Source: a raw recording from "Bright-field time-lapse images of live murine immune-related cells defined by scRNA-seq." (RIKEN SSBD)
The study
The depositors filmed single live mouse cells in bright field, then isolated each with an automated cell picker and profiled it by single-cell RNA sequencing, which gave its type. One set covers three cell lines (T cell, leukemia, hematopoietic progenitor); the other covers primary peripheral blood mononuclear cells (CD4+ T, CD8+ T and B cells).

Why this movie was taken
It is one of many recordings in a collection pairing images of live cells with sequencing-defined types, and was not chosen for any event. It shows one primary mouse CD8+ T cell. Greyscale transmitted light, Nikon Ti2-E inverted microscope, 20x objective, one focal plane, no fluorescent marker; brightness is optical contrast and depends on focus. 30 frames, 1 min apart, 0 to 29 min. The field is a 32 x 32 µm crop, enlarged 4x from 100 x 100 pixels (0.08 µm per pixel as shown), so fine detail is limited. Contrast is fixed; no frames were dropped or averaged. The crop appears to be re-centred on the cell in each frame (inferred), so travel cannot be read from position. No treatment or control is recorded; medium, temperature and substrate are unknown.

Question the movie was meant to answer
What do the outline, size and internal bright-field texture of this cell look like over 29 min, and do they change?

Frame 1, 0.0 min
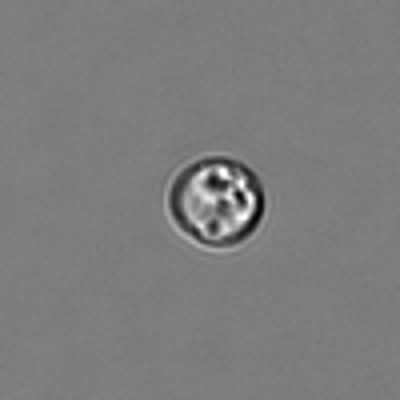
This is a single CD8+ T cell from mouse blood, a lymphocyte that would normally patrol blood and lymph nodes, using its T-cell receptor to scan other cells for foreign peptide on MHC class I. In a resting cell of this kind, the nucleus fills most of the volume, leaving a thin cytoplasmic shell with a few mitochondria and other organelles, often gathered on one side near the centrosome. Beneath the membrane, an actomyosin cortex holds the cell round; when chemokine or adhesive cues arrive, T cells elsewhere are known to polarize, with a leading edge and a trailing uropod. The recording asks whether this cell keeps its outline, size and internal texture over half an hour, before sequencing defines its type.

At the start the cell is rounded and unpolarized, about 7.5 µm across, the size expected of a small, unactivated lymphocyte. Its edge is smooth and continuous, without protrusions, blebs or a uropod, which suggests an intact membrane under even cortical tension and little adhesion. Several compact dense-looking patches lie inside, more strongly on one side; they are probably condensed chromatin and clustered organelles, but without a label, and with contrast that depends on focus, I cannot tell which.

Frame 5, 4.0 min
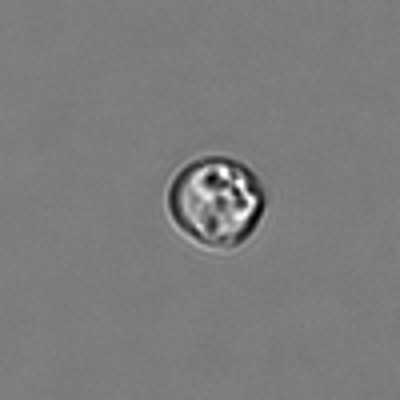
The T cell is starting to lose its even roundness, which suggests that tension in its actomyosin cortex is becoming uneven around the edge. Over four minutes, the margin beside the main cluster of dense patches flattens along one stretch, with a blunt corner at each end. The change builds gradually from about 1-2 min and persists, so it is more than flicker. Local actin assembly or myosin contraction could do this, and it may be an early step toward polarity, but there is no leading edge or uropod, and the width stays near 7.5 µm, giving no sign of swelling or shrinkage.

Inside, the elongated dense patch near this margin resolves into two adjoining bodies, and a small one becomes visible near the second corner. Organelles shifting in the thin cytoplasm would fit, as would a slight tilt bringing other structures into focus. The patches also rock together, about 7° clockwise by 3 min and back by 4 min, and the corner beside them swings the same way. This is probably the whole cell wobbling on a loose contact; it leaves no lasting rotation, so it does not explain the new flat margin.

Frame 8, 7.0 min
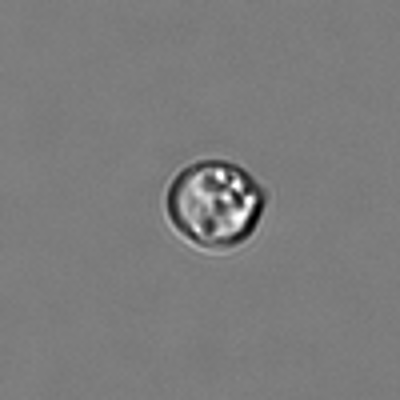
The T cell is concentrating its shape change at one corner, a modest step away from symmetry. Of the two blunt corners flanking the flattened margin, the one nearest the organelle-rich side sharpens from about 5 min and by 7 min carries a faint nub, well under a micron long. The other corner rounds off, so the cortex has relaxed or been reshaped there. Local actin assembly could push out such a nub; a small bleb, where pressure lifts membrane off a weakened cortex, or membrane folds would also fit. The cell becomes slightly narrower across the axis pointing to the nub, but it has no broad leading edge or uropod, so I would not call it polarized.

Inside, the two adjoining bodies again look like one elongated body, and the largest dense patch fades gradually. Small organelle movements or a slight tilt through the focal plane probably explain both, since the overall arrangement persists.

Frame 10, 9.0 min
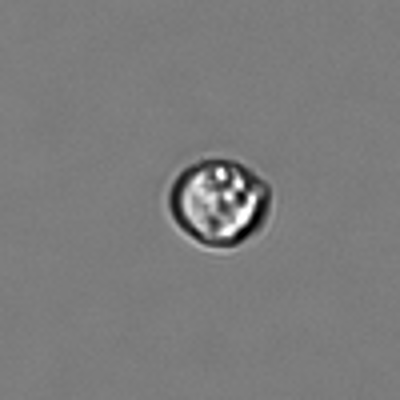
The T cell maintains the small protrusion at the corner where the nub began, now as a rounded outline. The corner already stood roughly 0.4-0.5 µm proud by 5-7 min and barely changes until 8 min; at 9 min it looks like a bulge about 1-1.5 µm wide, with a paler interior that shows no dense bodies. The edge contrast becomes heavier around the whole cell in the same minute, so a focus change probably accounts for part of the rounder look. In other cells, blebs swell quickly and are retracted over 1-2 min [PMC4632591]; a protrusion that built over several minutes and is still there fits that poorly. A small actin-supported ridge, or cortex that has yielded and been rebuilt in a bent shape, fits better, although a fresh bleb on top of the older corner remains possible.

The second corner, which had rounded off, looks sharper again, so cortical tension may still be being redistributed. The elongated body beside the bulge now looks compact, and other patches fade or shift; the focus change or a tilt may contribute. The cell body keeps its size, and one small protrusion does not establish polarity.

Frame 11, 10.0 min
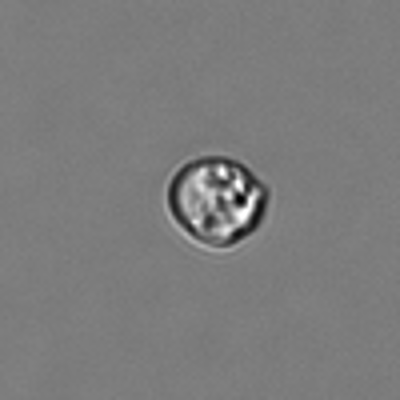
The T cell still holds its protrusion, which again looks like a short, blunt point continuous with the cell body rather than a rounded bulge. Its height, about 0.45 µm, is close to what it was before the bulge appeared. The edge contrast also returns to its earlier strength around the whole cell, so much of the apparent narrowing is probably a return of focus. A small bleb drawn in over the older corner by reassembling actin and myosin cannot be excluded with one image a minute. About five minutes of persistence as a corner favours an actin-supported or stiffened bend in the cortex over a single bleb cycle.

About a quarter of the way around the edge, a margin that was flat now bows outward, with a slight dent beside it. The cortex may be yielding there as tension shifts. The dense body beside the protrusion stays in place and looks more compact, and the other main patches keep their arrangement, turning by no more than a few degrees. Overall size is nearly unchanged, and the cell shows no clear front or uropod.

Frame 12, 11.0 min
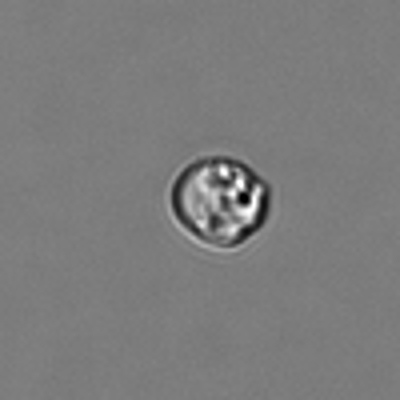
The T cell begins to draw its protrusion back toward the body contour. The blunt point seen at 10 min has flattened into a broader, lower shoulder, about 0.35-0.4 µm high, and the cell is slightly shorter along that axis. Actin and myosin pulling the cortex in, or the loss of local actin support, would fit. The corner has now stood for about six minutes, longer than the minute or two over which a typical bleb is retracted, so a slowly collapsing actin-supported ridge is the more likely reading. The remaining corner shows that even roundness has not returned.

The dense body beside it now appears rounder and sharper, just under a micron across. A lipid droplet, lysosome or other compact organelle could look like this. A structure turning end-on or moving into focus is as likely as a real change in shape, because the neighbouring patches keep their arrangement. The outward bow farther round the edge persists with little change, and the cell still has no front or uropod.

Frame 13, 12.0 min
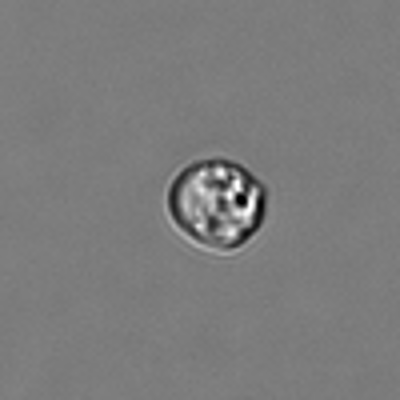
The T cell has paused in its reshaping, and the low shoulder left by the protrusion persists almost unchanged. A typical bleb would probably have been drawn back fully by now, so this slightly weakens the bleb reading. Cortex rebuilt in a bent shape, or a small actin-supported ridge, could hold such a corner. The margin farther round, where the cortex bowed outward, now curves a little more smoothly, which may mean tension is evening out there, but the change is close to the flicker between frames.

Inside, the compact dense body stays beside the shoulder with the same size and strong contrast, and the paler strip still separates it from the membrane. Its second minute in this form makes a momentary focus flicker less likely, though it does not reveal what the body is. The other patches keep their places and the cell its size, so there is still no sign of rolling, swelling or polarization.

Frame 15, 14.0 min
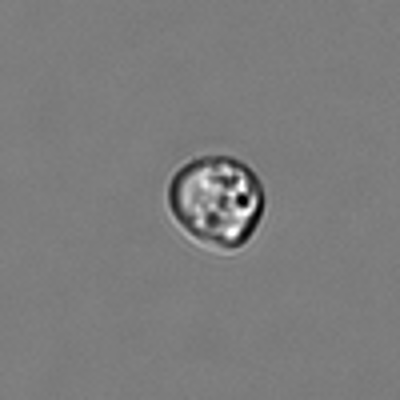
The T cell has given up its old shoulder and shifted the asymmetry to another part of its cortex. The shoulder softens by 13 min and has rounded away by 14 min, so whatever held it was temporary. Meanwhile, about a quarter of the way round the edge, where the margin bowed outward and close to where the second corner stood at 4 min, a blunt corner forms, flanked by a straightened margin and a shallow dent. Rebuilt, contractile cortex pulling the first site in while pressure or local actin assembly pushes out a weaker one would fit. The pale pocket inside the new corner could be organelle-poor cytoplasm, though refraction at the curved edge may brighten it.

The dense body and main patches turn together by about 9° clockwise over these two minutes, a small rocking movement. The new corner lies roughly 70° from the old one, so turning cannot have carried it there; the cortex itself has reshaped. The pale strip beside the dense body narrows as the margin flattens inward. The cell stays about 7.5 µm wide; this wandering deformation shows a live, adjustable cortex, but not yet a stable front or uropod.

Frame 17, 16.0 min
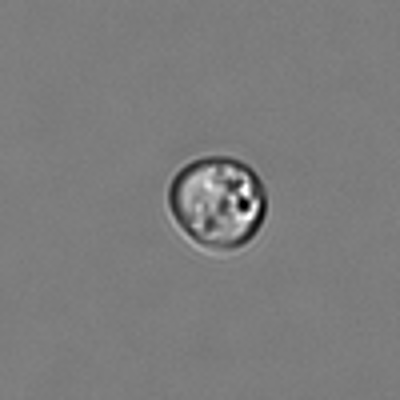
The T cell has pulled its second corner back into the body contour, and its cortex is returning to even tension. Most of the recovery happens by 15 min: the point blunts, the dent beside it fills out, and the pale pocket inside fades. By 16 min the margin is an almost continuous curve, rounder than at any point since the first protrusion. This corner was distinct for only a minute or two, which fits bleb-like bulging followed by actomyosin recovery better than the first site's long-lived corner did, although a collapsing actin-based protrusion remains possible. Because this asymmetry was also abandoned, it looks more like cortical fluctuation than polarization.

The cell also starts to widen. After holding steady, its average diameter rises by about 0.2 µm in two minutes, the main patches begin to move apart, and the internal contrast weakens. A slight rise in volume, or a cell settling and flattening, would do this; the change is still small. The contents turn about 6° clockwise over the same interval, continuing the small rocking.

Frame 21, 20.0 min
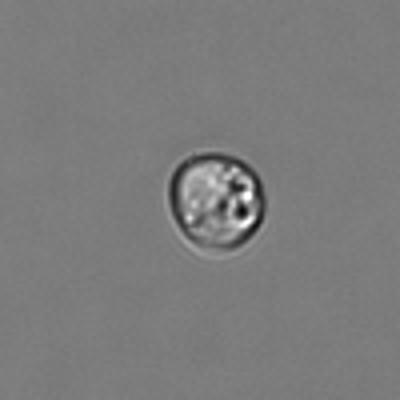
The T cell turns as a unit late in this interval, probably because its hold on the substrate slips, and it goes on widening throughout. From 16 to 18 min the contents rock back counterclockwise by about 10°, then return by about 4° by 19 min, while the margin beside the compact dense body draws into a shallow corner. Between 19 and 20 min that body, the patches beside it and the one across the cell all shift clockwise around the centre by about 22°. The outline turns by almost the same angle, so cortex and contents turned together, rather than the nucleus and organelles stirring inside a fixed cortex.

A free cell this small could turn at least this far in a minute by thermal motion alone, so rocking of only a few degrees in most other minutes suggests a weak attachment. Loosening of that contact, fluid drift or cortical contraction could each have released or driven the larger turn.

The average diameter grows steadily from about 7.6 to nearly 7.9 µm, and the internal landmarks move apart with it, so this is more than a blurred edge. Swelling with uptake of water, or gentle flattening at constant volume, would both fit the weakening contrast; tilt or slow focus drift may add to it. There is no front or uropod.

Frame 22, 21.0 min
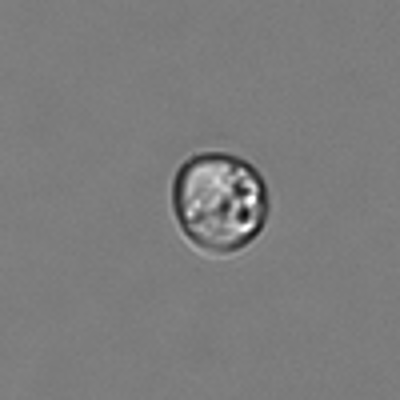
The T cell's turn is slowing, as though its weak hold on the substrate is taking effect again or whatever drove the turn has faded. The compact dense body, the patches beside it and the small structures across the cell shift about 5-10° further clockwise, against about 22° in the previous minute. Each shift is close to or below one original pixel, but structures on opposite sides move in opposite directions around the centre, as a turn requires. A step of this size is no larger than the cell's earlier rocking. The absence of recoil suggests that no stretched tether is pulling the cell back, although an elastic return between frames could be missed.

The shallow corner beside the dense body keeps its place relative to the contents, still favouring whole-cell turning over stirring inside the cortex. The margin there is beginning to look thinner. Two small bodies on the far side now sit closer together, more than a rigid turn explains; slight tilt or local organelle movement could do this. The widening continues only slightly in this minute, with no front or uropod.

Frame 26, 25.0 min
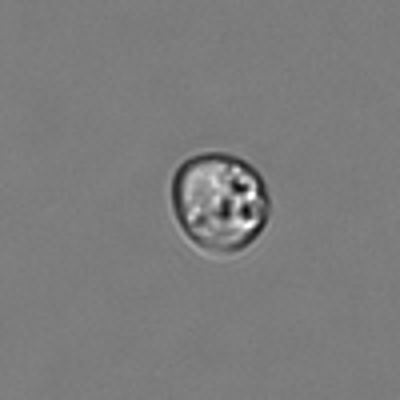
The T cell is pushing a new shallow bulge out of the cortex beside its compact dense body, in the shallow corner kept since before the turn. The margin there, already thinning at 21 min, thins further and the pale strip inside widens; by 25 min it stands only about 0.2-0.3 µm proud of the neighbouring edge, less than one original pixel, with a slight dent next to it. Gradual growth over several minutes is slow for a classical bleb, so local cortical weakening with slow yielding, or weak actin-driven protrusion, would both fit.

The cell also rocks. After little motion until 23 min and a clockwise drift of about 6° by 24 min, the contents swing back by about 13°, with opposite sides again moving in opposite directions. A loose attachment that allows thermal or tethered wobble fits this reversal better than a firm hold.

The central patch darkens and lengthens, probably through tilt or focus, though organelle movement is possible. The widening has levelled off by about 22 min, with the average diameter near 7.95 µm, and no sustained front or uropod has formed.

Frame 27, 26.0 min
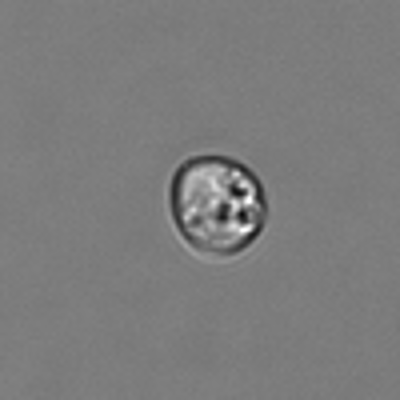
The T cell holds its new bulge instead of retracting it or developing it into a leading edge. The bulge keeps about the same height, its thin margin and the small dent beside it, and the dense body still lies behind the pale strip without entering. After slow growth, a minute without retraction again fits a classical bleb poorly. The local cortex has probably yielded until membrane and residual actin balance the internal pressure, although a weak actin-supported protrusion could also stall like this.

The cell also rocks back clockwise by roughly 5°, undoing part of the previous swing. The dense bodies beside the bulge and the patch across the cell turn by similar angles, and the elongated central patch tilts the same way, so the contents move nearly as a rigid unit. The bulge appears to follow, favouring whole-cell turning over internal stirring. Small reversals like this support a loosely held, wobbling cell. Overall size is unchanged, and polarity has not emerged.

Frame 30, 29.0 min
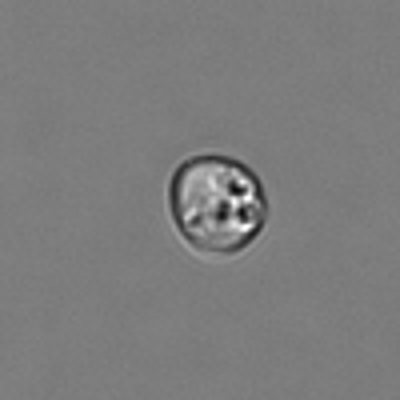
The T cell maintains its shallow bulge to the end of the recording, neither drawing it in nor extending it into a leading edge. The thin margin, small dent and pale strip beside the dense body persist, about eight minutes after the margin began to thin. That is too long for a typical bleb that swells and quickly retracts; a softened cortex in near balance with internal pressure, or a weak actin-supported bulge, fits better.

The cell keeps rocking. The contents turn about 5° clockwise by 27 min, hold there, then swing back by about 8° by 29 min, again on opposite sides of the centre. This supports a loose attachment, though each shift is near one original pixel. The far patch lengthens, probably through tilt or focus.

Over 29 minutes, the cell's outline deforms locally and its texture varies within a largely preserved arrangement. Its average diameter is now about 7.9 µm against 7.4 µm at the start, a gain of very roughly 15% in projected area made between about 14 and 22 min and then held. Moderate swelling or flattening would fit; the continued rocking argues against firm spreading on the substrate. The cell stays unpolarized, with no visible sign of migration or of membrane rupture.

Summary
A resting CD8+ T cell probably keeps its shape by balancing internal pressure against a thin actomyosin cortex, so local changes in cortical strength or actin assembly can bend the outline. This cell begins round, about 7.4 µm across. Its margin flattens by 4 min, and a corner beside the organelle-rich side stands roughly 0.4-0.5 µm proud from about 5 min. It persists to 12 min and is lost by 14 min, when a second corner stands about a quarter of the way round. That corner is gone by 16 min. From about 14 to 22 min the whole cell widens to about 7.9 µm, then holds. It rocks by 5-10° for much of the recording, and between 19 and 20 min cortex and contents turn together by about 22°, which suggests a loose attachment. From about 21 min the margin beside the dense body thins, and a shallow bulge forms there and persists to 29 min. The second corner's short life fits blebbing with cortical repair; the first corner and last bulge last too long for a typical bleb, which is retracted in 1-2 min in other cells [PMC4632591]. The cell never forms a sustained front or uropod.

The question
The movie answers most of it. The outline clearly changes: smooth at 0 min, protruding from 5 to 12 min, cornered at 14 min, rounder at 16 min, and shallowly bulging at 25-29 min. The bulge looks largest at 9 min partly because focus changed in that minute. Size also changes: average diameter rises by about 0.5 µm, very roughly 15% in projected area, and internal landmarks move apart with the edge, so a blurred margin alone does not explain it. Whether volume rose or the cell flattened cannot be told from one plane, and tilt or slow focus drift may contribute. Texture changes too: the dense body is darkest and most compact from about 10 to 17 min, internal contrast weakens between 14 and 21 min and partly recovers, while much of the arrangement persists, turned. One plane without labels cannot identify the structures. Other CD8+ cells in the collection become elongated with long extensions within half an hour, so the quiet, rounded state is one of several that such cells show.

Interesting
1. The cell widens over about eight minutes and then stops. If it stayed near spherical, volume would rise by roughly a quarter, enough to dilute the contents and weaken contrast; at constant volume it would have flattened instead. Mouse thymocytes in isotonic medium hold their volume for 20 min [PMC3257120], so swelling would call for a cause. I am fairly confident of the widening, not of its mechanism. Three-dimensional imaging of labelled membrane, with medium osmolarity recorded, would separate these.

2. The deformations have different lifetimes: a minute or two for the second corner, about eight minutes for the first, and at least five for the last bulge. The two long-lived ones form near the same dense body, so organelles or the centrosome may lie beneath a persistently different patch of cortex. The difference in lifetime is fairly clear, the link to the dense body uncertain. Imaging every second with membrane, F-actin, myosin and centrosome markers, with and without myosin or Arp2/3 inhibition, would test both.

3. The cell rocks, makes one larger turn, then rocks again. Thermal motion could turn a free cell this size by more than it usually moves in a minute, so a weak tether may restrain it and have slipped once. I am confident of turning, less so of tethering. Tracking labelled membrane and nucleus on adhesive and non-adhesive surfaces, with dead cells or beads as passive controls, would test it.

